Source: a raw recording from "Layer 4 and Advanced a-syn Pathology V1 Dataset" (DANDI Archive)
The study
Alpha-synuclein preformed fibrils, which seed Lewy-like aggregates, were injected into mouse primary visual cortex (V1), and neuronal calcium was imaged there in vivo to follow layer 4 activity 3-6 months later and, in other mice, an advanced stage of pathology.

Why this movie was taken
It is one of many recordings in that collection, a spontaneous activity run 4 months after injection in a live Scnn1a-Cre:GCaMP8s mouse. The file does not say whether this mouse received fibrils or was a control. Two-photon imaging shows GCaMP8s, mainly in layer 4 excitatory neurons; it brightens when they fire and does not label aggregates. Left: fluorescence at one fixed contrast. Right: rise above each pixel's 30th percentile in this clip (dF/F), black 0% to white +91%, with extra smoothing and dim pixels damped; falls below baseline are not shown. Fine speckle is noise and embossed edges are tissue motion. Imaging was at 10 Hz; four raw frames are averaged per movie frame (0.4 s), so brief events are blurred. The clip covers 59.6 s (150 frames) from raw frames 151-750 of 3000. Frames were rigidly aligned (largest shift 2 px) and reduced from 512 to 320 px. Bleaching is uncorrected, the scale is unknown, and the picture may be rotated or mirrored.

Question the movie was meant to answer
What calcium activity, if any, occurs in labelled V1 neurons during a spontaneous run, and where and when?

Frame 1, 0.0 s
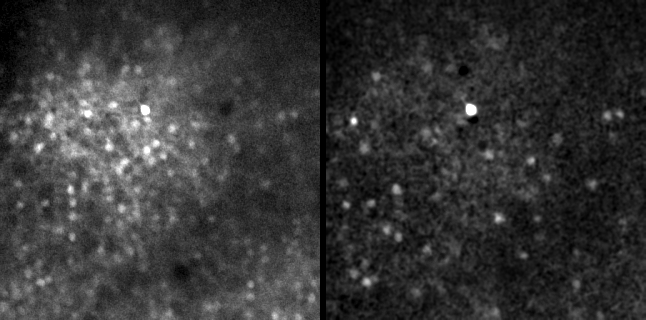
These are excitatory neurons, mainly layer 4, in the primary visual cortex of a living mouse. Layer 4 cells receive thalamic visual input, excite one another and relay activity to layer 2/3; without a set stimulus, their firing reflects thalamic drive, recurrent input and arousal. Each spike opens voltage-gated calcium channels, and GCaMP8s brightens as it binds the entering calcium, then dims over a few hundred milliseconds or more as the cell clears it. Alpha-synuclein is normally a presynaptic protein; fibril seeds can template its aggregation and disturb synapses and excitability. This recording asks how these neurons fire spontaneously, but it cannot assign this mouse to fibrils or control.

At the outset the population is sparsely active. Labelled cell bodies are packed into one dense patch and thinner elsewhere, which probably reflects reporter expression and the tissue in focus. The few dark, rounded gaps are probably blood vessels. About twenty separated somata sit modestly above their own baselines, while one neuron in the patch saturates the dF/F scale, consistent with recent strong firing. Many resting-bright neighbours show little rise, so brightness alone does not mean activity. One frame cannot show whether these elevations are starting or decaying.

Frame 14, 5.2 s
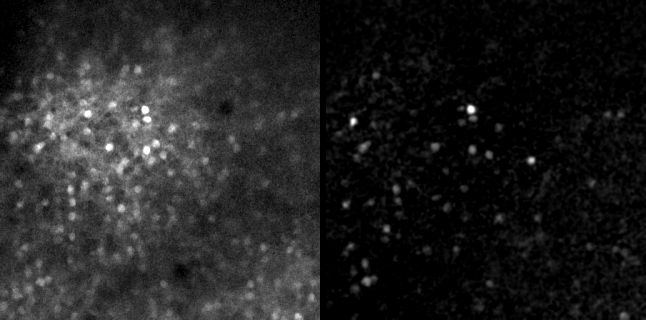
Individual neurons fire at different times, with no population-wide burst of cell bodies. In the column of somata below the dense patch, one cell climbs by 1.6 s, peaks around 2.0–2.4 s and is mostly down by 3.6 s, the rise and fall expected from a short spike burst followed by calcium clearance. A cell in the patch peaks later, at 2.8 s, and fades more slowly; another, in the patch's centre, rises by 3.6 s and stays modestly elevated; a third, at the patch's edge, brightens at 4.8–5.2 s. Neighbours do not follow in step, so local input or recurrent excitation is not recruiting them together.

The saturated neuron stays high throughout, and so does a second one at the patch's outer flank. GCaMP8s would have dimmed after a single burst, so both probably keep firing, although chronically raised calcium is possible.

The diffuse signal between somata eases after 4.0 s and then drops by roughly a tenth across the whole field in a single 0.4 s step to 5.2 s. Calcium in dendrites and axons may have fallen as shared drive or arousal waned, but a slight focus change could contribute.

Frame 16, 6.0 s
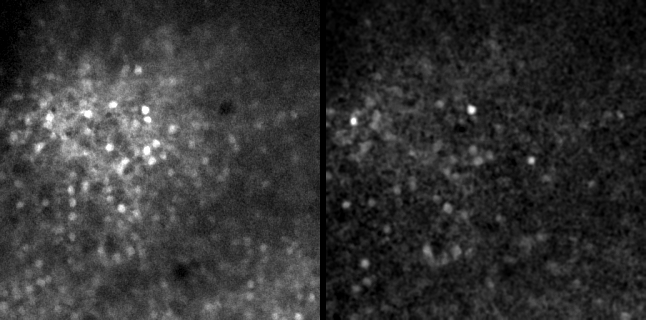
The diffuse signal between cell bodies recovers, reversing the drop seen at 5.2 s. It lifts first within the dense patch at 5.6 s, then faintly across most of the field by 6.0 s. This could be calcium entering many dendrites and axons as shared input or arousal rises.

A small arc of neighbouring somata below the patch also brightens together at 6.0 s, and scattered cells within the patch rise too. Such local synchrony would fit shared thalamic or recurrent drive. However, other somata fade at the same moment, including the one touching the saturated neuron and several in the column below the patch, and some outlines change. The brain probably shifted slightly in depth, as it does when a mouse moves, so co-firing is not secure.

The saturated neuron stays high, and the cell that brightened at the patch's edge remains strongly elevated, so its calcium outlasts a single brief spike burst. An isolated neuron beyond the opposite side of the patch dims gradually, consistent with calcium clearance.

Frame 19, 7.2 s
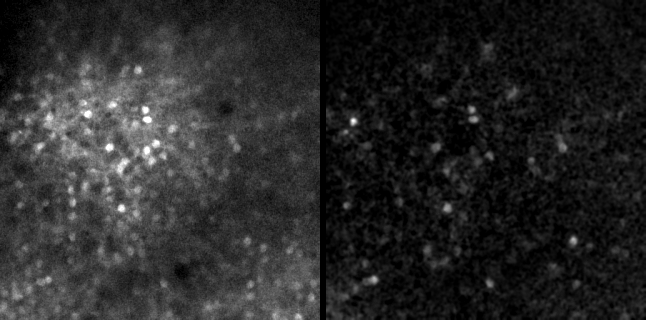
The neuron that began saturated finally loses calcium: it is still near the top of the scale at 6.0 s and at about half of that by 6.8–7.2 s, as expected when a long spike train slows or stops. Because it can clear its calcium, repeated firing explains its earlier level better than a chronic rise. The other strongly active neuron, at the patch's outer flank, stays high, so the two long-firing cells are not driven together.

The diffuse calcium rise between cell bodies also proves brief. It is still strong across the field at 6.4 s and falls to roughly half by 6.8–7.2 s. Many dendrites and axons probably received a short pulse of shared input, with GCaMP8s dimming as calcium was cleared, though a passing depth shift could still contribute.

Other somata follow their own courses. The elevated neuron at the patch's edge decays while its neighbour farther out climbs from 6.4 to 7.2 s; these opposite courses argue against a common focus change, but do not show that one drives the other. A cell in the patch's centre brightens by 6.4 s and holds much of its rise, and several scattered neurons brighten by 6.8–7.2 s. The arc of somata below the patch stays up through 6.4 s and fades unevenly, making genuine co-firing somewhat more plausible.

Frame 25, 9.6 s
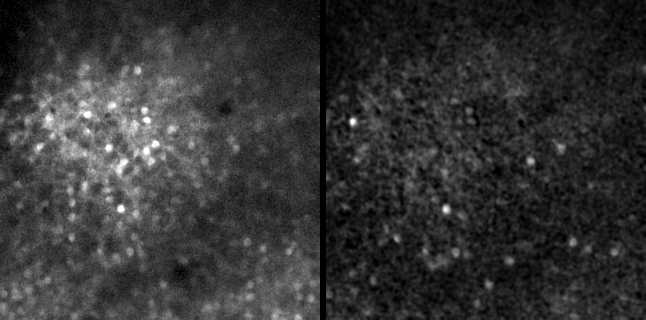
The neurons keep firing sparsely and on separate schedules. The neuron at the patch's edge that had just decayed fires again: it begins to rise at 7.6 s, is bright from 8.0 to 8.8 s and is dimming by 9.6 s. That plateau suggests a spike train rather than one brief burst. Its neighbour farther from the patch peaks at 7.6 s and fades from 8.0 to 8.8 s while this cell stays high, so the two alternate rather than share one drive. Two touching somata within the patch instead dim together, the formerly saturated neuron and the one beside it, consistent with calcium clearing after earlier firing. Below the patch, one soma strengthens by 8.8 s, and another, at its lower border, climbs steadily to a peak at 9.6 s.

Diffuse signal is low at 8.4 s, then rises again by 9.6 s, by a similar fraction across the patch and the sparsely labelled tissue around it. This could be another wave of widely shared input to dendrites and axons, but few somata join it and some outlines look embossed, so tissue motion probably contributes.

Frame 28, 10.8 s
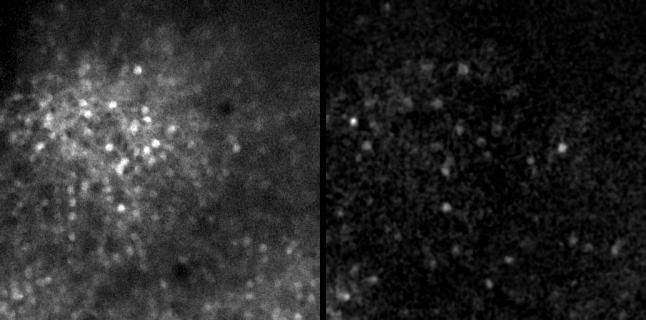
The diffuse calcium rise is another brief, field-wide pulse: it is still present at 10.0 s, weakens by 10.4 s and falls to its low point at 10.8 s, probably as dendrites and axons clear calcium after shared input. Several patch somata stand out modestly as it fades. One in the centre brightens at 10.0 s and persists, a few more rise by 10.4 s, and one at the patch's outer margin strengthens at 10.8 s. This could be loosely synchronous firing, but a small depth shift could also bring somata into focus while changing the background.

Clearer evidence for independent firing comes from two cells outside the patch. The one with the earlier plateau decays, while its neighbour farther out climbs from 10.0 to 10.8 s. The neuron at the patch's lower border declines, then holds a moderate level, perhaps through a few further spikes. Far below the patch, near the field's corner, another soma brightens at 10.8 s. The neuron at the patch's outer flank stays high, whereas the one that began saturated is now close to its baseline.

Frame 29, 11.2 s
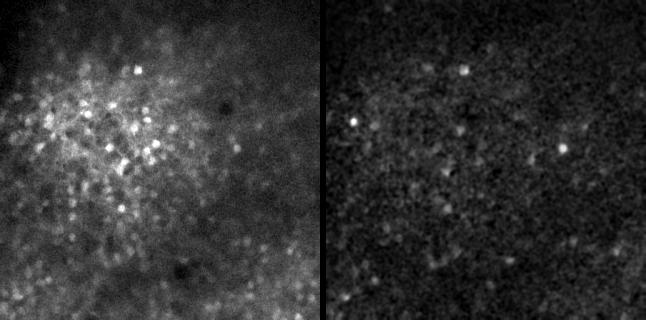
The diffuse calcium signal rises again within 0.4 s of its low point, across nearly the whole field as the preceding pulse did. A widespread input or arousal change reaching many dendrites and axons could do this. However, several somata change outline and gain dark edges at the same moment, so the brain probably also shifted, and part of the rise may be tissue entering or leaving focus.

Cell bodies do not rise together. The neuron at the patch's outer margin and the one farther out beyond the patch both climb further, extending increases already under way, so continued spiking is likely. The neuron at the patch's lower border and the soma near the far corner simply hold their level, standing out less as the background rises, while two modestly raised patch neurons sink into it. This could be calcium clearance, although movement could exaggerate it. A few somata below the patch brighten faintly together, too weakly to establish co-firing. The neuron at the patch's outer flank stays high.

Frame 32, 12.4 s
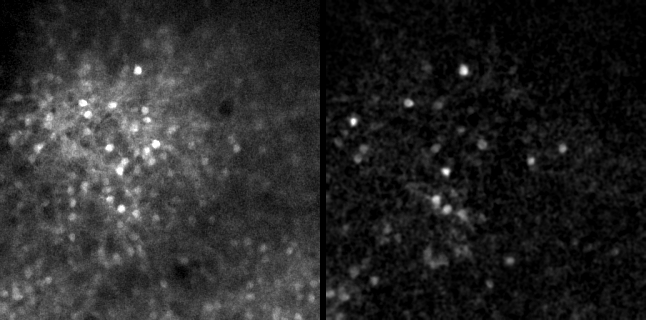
A small group of neighbouring neurons now fires nearly together. Four somata in a short row at the patch's lower border brighten from 11.6 s, one of them from an already modest level. The third fades after an early peak and the fourth is almost gone by 12.4 s, while the first two stay high. Shared thalamic or recurrent input could recruit such a cluster, with each cell then spiking for a different time. This is the strongest case so far for local co-firing, because the diffuse signal falls across the field as the row strengthens. A depth shift remains possible but explains the staggered decays poorly.

Elsewhere, the neuron at the patch's outer margin jumps to saturation at 11.6 s and stays high, so it probably keeps spiking. A soma in the upper patch climbs steadily to 12.4 s, and a central one strengthens by 12.0 s. Beyond the patch, the farther neuron dims while its nearer neighbour rises again at 12.0 s, reversing their earlier roles. The neuron at the patch's outer flank, high since the start, remains so.

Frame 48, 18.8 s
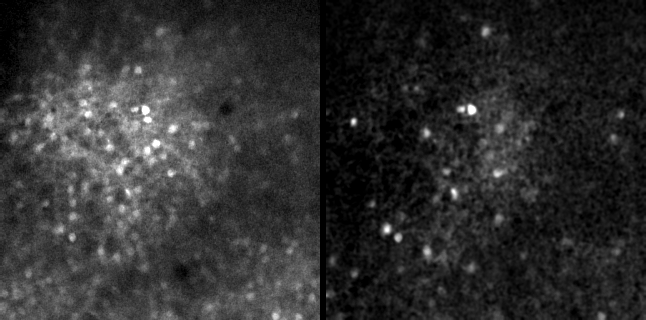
Activity passes to a new set of neurons, still without a population-wide somatic burst. The short row at the patch's lower border fades by 15.6 s, as does the strongly active cell at its upper edge, bright through 13.6 s, consistent with calcium clearing as firing slows. The pair beyond the patch also dims.

The patch neuron that began the clip saturated, and had fallen almost to baseline, fires again: it rises from 14.0 s, saturates by 15.6 s and stays there, so its long spike trains recur after several seconds of near-silence. The signal touching it grows more slowly to 18.8 s; this could be an adjacent soma or one of its own processes. A neuron in the lower patch climbs gradually from 15.2 s to a strong peak at 18.0 s. Below the patch, one of two neighbouring cells is strong by 16.8 s and its partner rises further by 18.8 s, perhaps through shared input with different firing.

Diffuse calcium signal is low at 14.4–15.6 s, then builds to 18.8 s, most strongly on one flank of the patch and hardly at all on the opposite flank. This slower, local rise suggests regional input to dendrites and axons, though gradual tissue tilt is possible.

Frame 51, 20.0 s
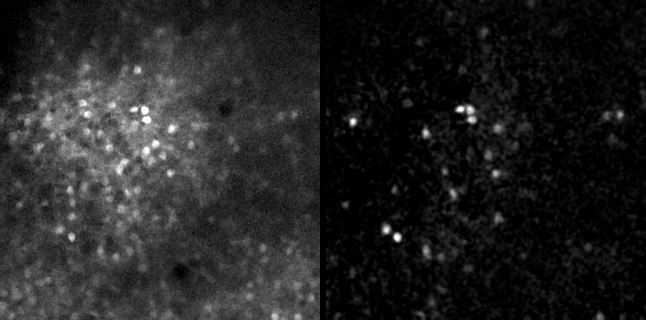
Three touching neurons within the dense patch are now active together but on different courses. The small signal beside the strongly firing cell saturates by 19.2 s and stays high while that cell comes down from its peak. This favours the adjacent-soma reading over a process of the same cell. A third soma just below them appears in dF/F at 19.2 s and strengthens to 20.0 s, consistent with fresh spiking. Shared or recurrent input could link these neighbours, but the order of their rises does not show that one excites the next.

Below the patch, the paired neurons also trade roles: one reaches saturation as its partner fades, which fits firing in one and calcium clearance in the other. Beyond the opposite side, two neighbouring somata brighten modestly by 20.0 s.

The diffuse signal on the patch's flank collapses between 19.2 and 20.0 s, probably as the input to dendrites and axons wanes. A depth shift could add to this but would not easily produce the opposite changes within touching cells.

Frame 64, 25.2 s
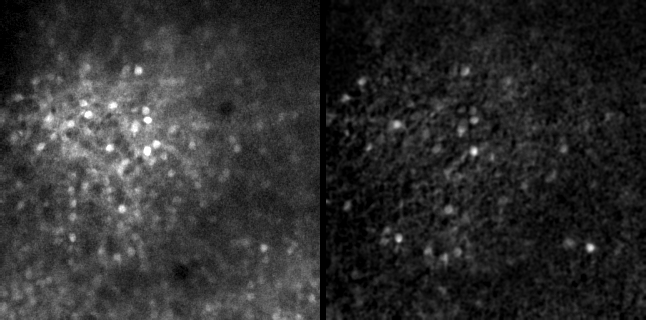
The active set turns over again as firing winds down in most of the previously active cells. The three touching neurons all dim through 22.4 s. Two are nearly gone by 23.6 s, while the third, which joined last, dips at 22.8 s, recovers by 23.6 s and is still moderately raised at 25.2 s, so each cell's calcium follows its own firing. The neuron at the patch's outer flank also fades after about 20 s of continuously high calcium, which makes sustained spiking more likely than a fixed calcium load.

New neurons take over from 23.2–23.6 s. One in the patch's centre brightens, dips at 24.4 s and recovers, perhaps through separate bursts; another in the outer patch strengthens to 25.2 s, while a third at the margin peaks near 24.4 s and decays. Far beyond the patch, two neighbours appear together by 21.6 s, suggesting shared input, but only one strengthens. Below the patch, the earlier pair decays until one cell fires again at 25.2 s.

Diffuse signal sits in a trough at 22.4–22.8 s and rebounds across the whole field within 0.4 s, by 23.2 s. Input to dendrites and axons may have returned abruptly, but embossed edges at 25.2 s show that tissue motion contributes.

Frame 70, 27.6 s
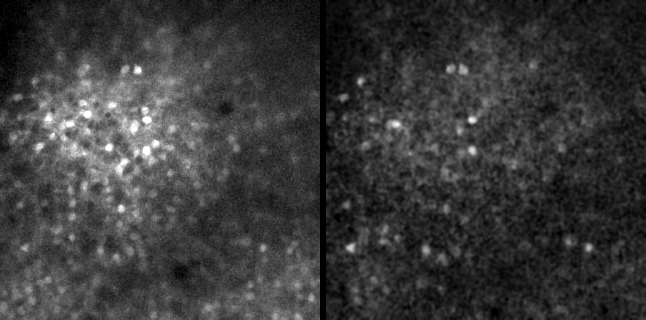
Activity in the dense patch is now carried by a few neurons that fire for seconds at a time but on different schedules. The last-joining member of the earlier touching trio climbs from a modest level at 25.2 s to a strong peak at 26.8 s, consistent with spikes arriving faster than calcium is cleared. A close neighbour does the reverse, falling from its 25.6 s peak and recovering at 27.6 s, which suggests a pause and then renewed firing.

At the patch's margin, two adjacent somata strengthen together from 26.4 to 27.6 s, after one had dimmed at 26.0 s. Shared input is plausible, because one of them starts from its baseline and both outgrow the modest background changes. A soma beyond the patch's lower border appears only briefly at 26.8 s, as after a short burst. Below the patch, the cell that fired at 25.2 s fades, and a distant soma brightens abruptly at 27.6 s.

Diffuse signal is lowest at 26.0 s, edges up, then surges across the whole field at 27.6 s to about a fifth or more above its baseline, the strongest such pulse so far. It is probably input to dendrites and axons, though a depth shift could add to it.

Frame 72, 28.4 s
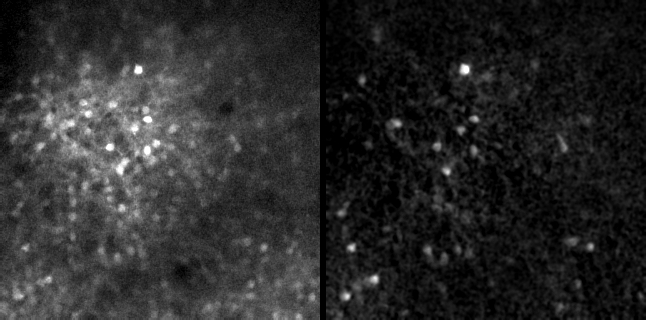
The two adjacent neurons at the patch's margin, which had been rising together, now part ways. Both are moderate at 27.6 s, one weakens at 28.0 s, and by 28.4 s it is nearly gone while its partner saturates. A strong new spike burst in one and calcium clearance in the other would explain this. Any input they shared therefore did not keep them firing in step.

New cells join as the diffuse signal falls across the field, probably because dendrites and axons are clearing calcium. A soma at the patch's lower border appears at 28.0 s and strengthens, and a central one follows by 28.4 s, while another patch neuron fades steadily. Far below the patch, one soma brightens at 28.0 s and a neighbour by 28.4 s, perhaps sharing input at slightly different times. Falling background with rising somata favours local firing, though a depth shift could sharpen the contrast.

Beyond the patch, a small spot becomes an elongated streak, possibly a soma with its process, or tissue displacement.

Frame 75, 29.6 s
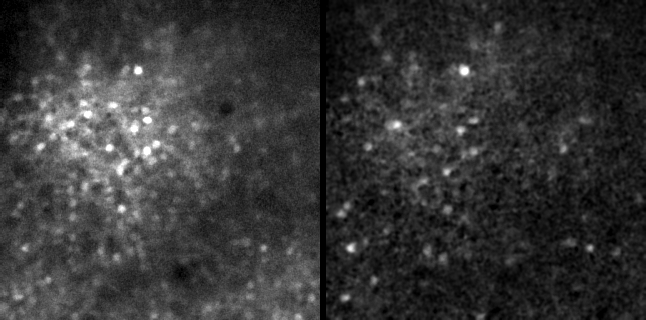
The neurons recruited far below the patch now follow different courses, so the active set keeps turning over. One falls steadily through 29.2 s, as does a central patch cell, consistent with short bursts followed by calcium clearance. Its neighbour nearer the corner only dips at 29.2 s and is climbing again by 29.6 s, so it probably keeps spiking. A soma at the patch's lower border jumps up at 29.2 s and is already fading at 29.6 s, probably after a brief burst of its own. Two other cells gain calcium: one inside the patch strengthens steadily from 28.8 s, and one outside it dips, then recovers by 29.6 s, suggesting renewed spiking. The neuron at the patch's upper margin that saturated at 28.4 s stays high.

Diffuse signal bottoms at 28.8 s and spreads over the patch and surroundings by 29.6 s, again probably input to dendrites and axons, though changing soma outlines implicate motion too. The earlier streak beyond the patch is a compact spot again by 28.8 s; since two touching labelled somata lie there, this favours tissue displacement over a process.

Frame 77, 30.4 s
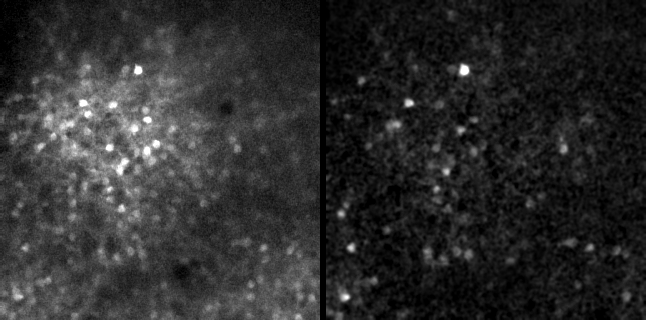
One neuron in the upper part of the dense patch starts firing abruptly: it is weak at 29.6 s, near the top of the scale at 30.0 s and down by about a quarter at 30.4 s. A rise completed within a frame fits a strong spike burst, since calcium enters much faster than it is cleared. A close neighbour lower in the patch fades over the same interval, so the two are not following one drive.

A soma at the patch's lower border also appears at 30.0 s and persists. Farther below, two adjacent somata strengthen by 30.4 s, perhaps through shared input, while a cell near the field's corner brightens strongly. The neuron at the patch's upper margin that saturated at 28.4 s stays saturated.

Diffuse signal is still high at 30.0 s, when embossed edges betray movement, then drops widely by 30.4 s. Dendrites and axons are probably clearing calcium after another brief input pulse, but refocusing may contribute and makes the weaker somatic gains less certain.

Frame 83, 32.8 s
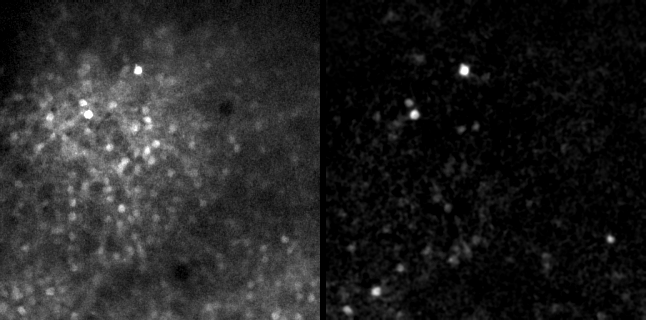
Firing in the upper patch passes to a new cell as much of the earlier group goes quiet. The neuron that fired abruptly at 30.0 s rebounds at 31.6 s, then dims to a modest level, so its calcium outlasts a single brief burst and renewed spikes probably sustained it. Its immediate neighbour shows no distinct rise at 32.0 s, yet is near the top of the scale at 32.4 s and remains high at 32.8 s, as expected from a strong burst.

Several somata toward the patch's lower border stay modestly active to 31.6 s, then fade. Two somata far below the patch also start at 32.4 s, as does one on the opposite side of the field, so four widely separated cells begin within the same 0.4 s; a common input is possible, but with so many cells in view their similar timing may be coincidence.

Diffuse signal swells around 31.6 s, with motion-embossed edges, and is very low by 32.8 s. Waning input to dendrites and axons could explain that fall and the widespread somatic fading, though a depth shift could contribute. The neuron at the patch's upper margin stays saturated.

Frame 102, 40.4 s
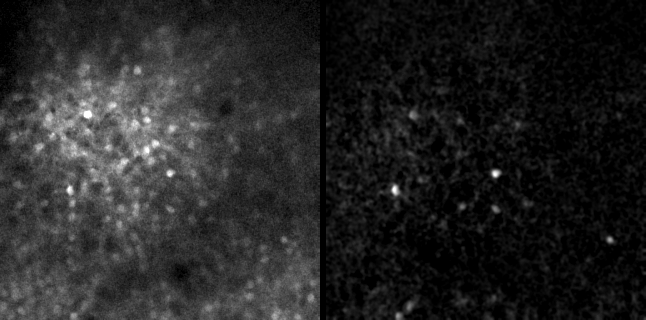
The neuron at the patch's upper edge that had stayed saturated finally winds down. It is still bright at 34.0 s, dim at 35.2 s, faint at 36.8 s and indistinguishable from its baseline by 38.0 s. Because this cell can still clear its calcium, the earlier high level more likely reflected repeated firing than permanently raised calcium. The neuron that fired at 32.4 s fades more gradually, lasting through 36.8 s, perhaps with occasional spikes.

Firing shifts to the patch's lower border. Two neighbours are bright at 36.8 s, perhaps through shared input, but one is nearly gone at 38.0 s while the other strengthens and stays high to 40.4 s. The isolated neuron on the opposite side stays strong through 38.0 s, then dims. Around 38.8 s these last two cells are almost the only ones left active, so the population passes through a hush without falling wholly silent. A cell in the column below the patch is newly bright at 40.4 s.

Diffuse signal sinks below its usual level around 35.2 and 38.8 s, by roughly 10–20%, and returns across the whole field by 40.4 s, probably with renewed input, though tissue motion remains possible.

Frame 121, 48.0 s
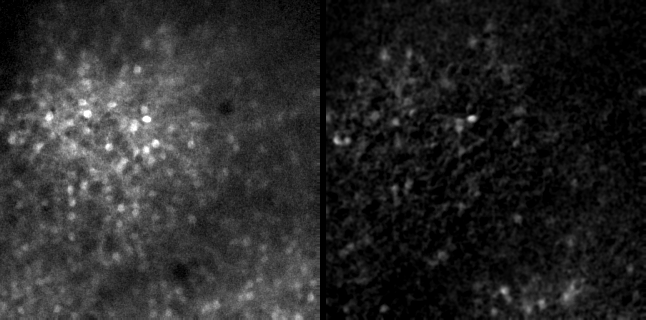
Neurons far below the dense patch, near one corner of the field, now fire as a local group. A faint, hazy rise there at 41.6 s becomes strong signal in about five neighbouring somata by 42.8 s, including a touching pair. They stay high at 44.0 s, dim together by 45.6 s and are mostly gone by 46.8 s. The diffuse signal between these somata is raised too, by about 10–14% around 42 s against 5–6% over the rest of the field. So dendrites and axons there probably share the event, as expected of recurrent or thalamic input. Because active and inactive tissue stay equally in register, a depth shift is unlikely. The plateau suggests spiking for over a second, then calcium clearance.

Other cells keep separate schedules. The lower-border neuron decays by 42.8 s, while the cell in the column below the patch dips at 41.6 s and partly recovers, probably with renewed spikes.

Diffuse signal is minimal around 45.2 s and returns by 46.8 s, when two adjacent patch somata brighten; one is stronger at 48.0 s. A new group also lights up far below the patch, but smeared somata and embossed edges show movement, so its co-firing is uncertain.

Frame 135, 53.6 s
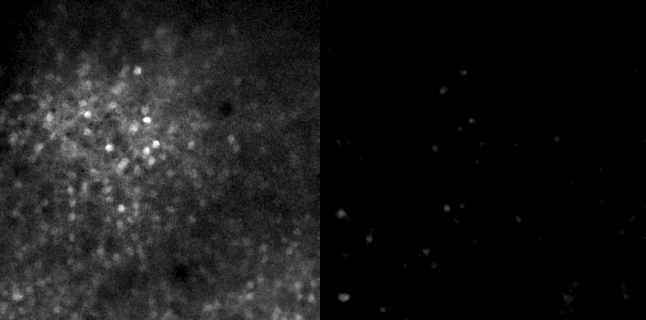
The mouse probably moves during this interval, and the neurons go from sparse firing, through a stretch too smeared to read well, to a brief joint rise and then near-quiet. Somata blur into streaks at 50.8–51.6 s and are sharp again by 52.0 s. Running can raise firing in V1, but layer 4 excitatory cells do so less consistently in darkness than during visual stimulation [PMC5030095], and here the diffuse signal cannot be separated from displacement.

On either side of the blur, firing changes hands. A touching pair at the patch's outer edge is strong again at 49.2–49.6 s, fades from 50.0 s and is nearly gone by 51.6 s. A patch neuron peaks near 50.0 s, while one below the patch holds through 50.8 s, suggesting continued spikes. As the image sharpens at 52.0–52.4 s, about fifteen scattered cells rise together, among them two upper-patch cells, a central one and several distant ones; this could be a shared drive after movement, though refocusing exaggerates it. The group far below persists at 48.8 s in sharper tissue, making its earlier co-firing more plausible.

By 53.6 s diffuse signal has fallen steeply and almost all somata have dimmed together. Waning shared drive with calcium clearance fits, though a depth shift could contribute.

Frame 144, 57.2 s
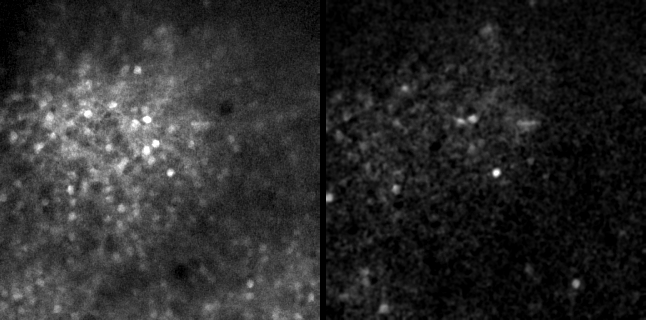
The population falls almost completely quiet for about a second, then a few neurons resume firing. From 54.4 to 55.2 s nearly all somata and the diffuse signal drop to or below baseline while the cells stay sharply outlined. A widespread loss of recurrent and thalamic drive, with calcium cleared everywhere, could explain this. Sharp somata argue against gross defocus, and the diffuse signal falls by about a quarter in the patch while steady somata lose only about an eighth of their contrast, so dimmer illumination alone does not account for it. A small depth shift could still contribute, and sparse spiking may go unseen.

By 56.0 s the neuron at the patch's lower border that was active around 36.8–40.4 s is bright again; it saturates by 56.8 s and holds at 57.2 s, suggesting repeated spiking. In the patch, one soma rises first and its touching neighbour is clearer by 57.2 s, perhaps through shared input. A cell at the field's edge and another far below the patch also stay raised.

Diffuse signal builds more slowly to 57.2 s across most of the field, probably from input returning to dendrites and axons. An elongated labelled element beyond the patch, perhaps a process, brightens in place while round somata nearby keep their shape.

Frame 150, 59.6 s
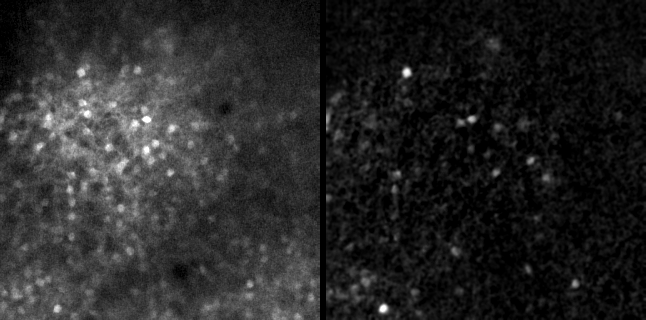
Sparse, staggered firing is re-established after the quiet spell, carried by a few neurons that each hold their calcium high for a second or more. A cell at the dense patch's upper edge is faint at 57.6 s, near saturation by 58.0 s and has only begun to dim by 59.6 s. Far below the patch, another climbs to saturation by 57.6 s and stays there. Both probably keep spiking.

The neuron outside the patch's lower border dips at 58.0 s, partly recovers by 58.4 s and then fades, consistent with a pause, a few more spikes and calcium clearance. The touching pair declines slowly together, while a cell in the column below the patch peaks only briefly at 59.2 s. Two neighbours beyond the patch are clearer by 59.6 s, perhaps sharing input.

Diffuse signal falls at 58.0 s, partly returns at 58.4 s and wanes again without recruiting most somata. Input to dendrites and axons may be fluctuating. The elongated element beyond the patch stays in one place, rising and fading by 59.6 s, which suits a labelled process or an out-of-plane cell carrying its own calcium signal.

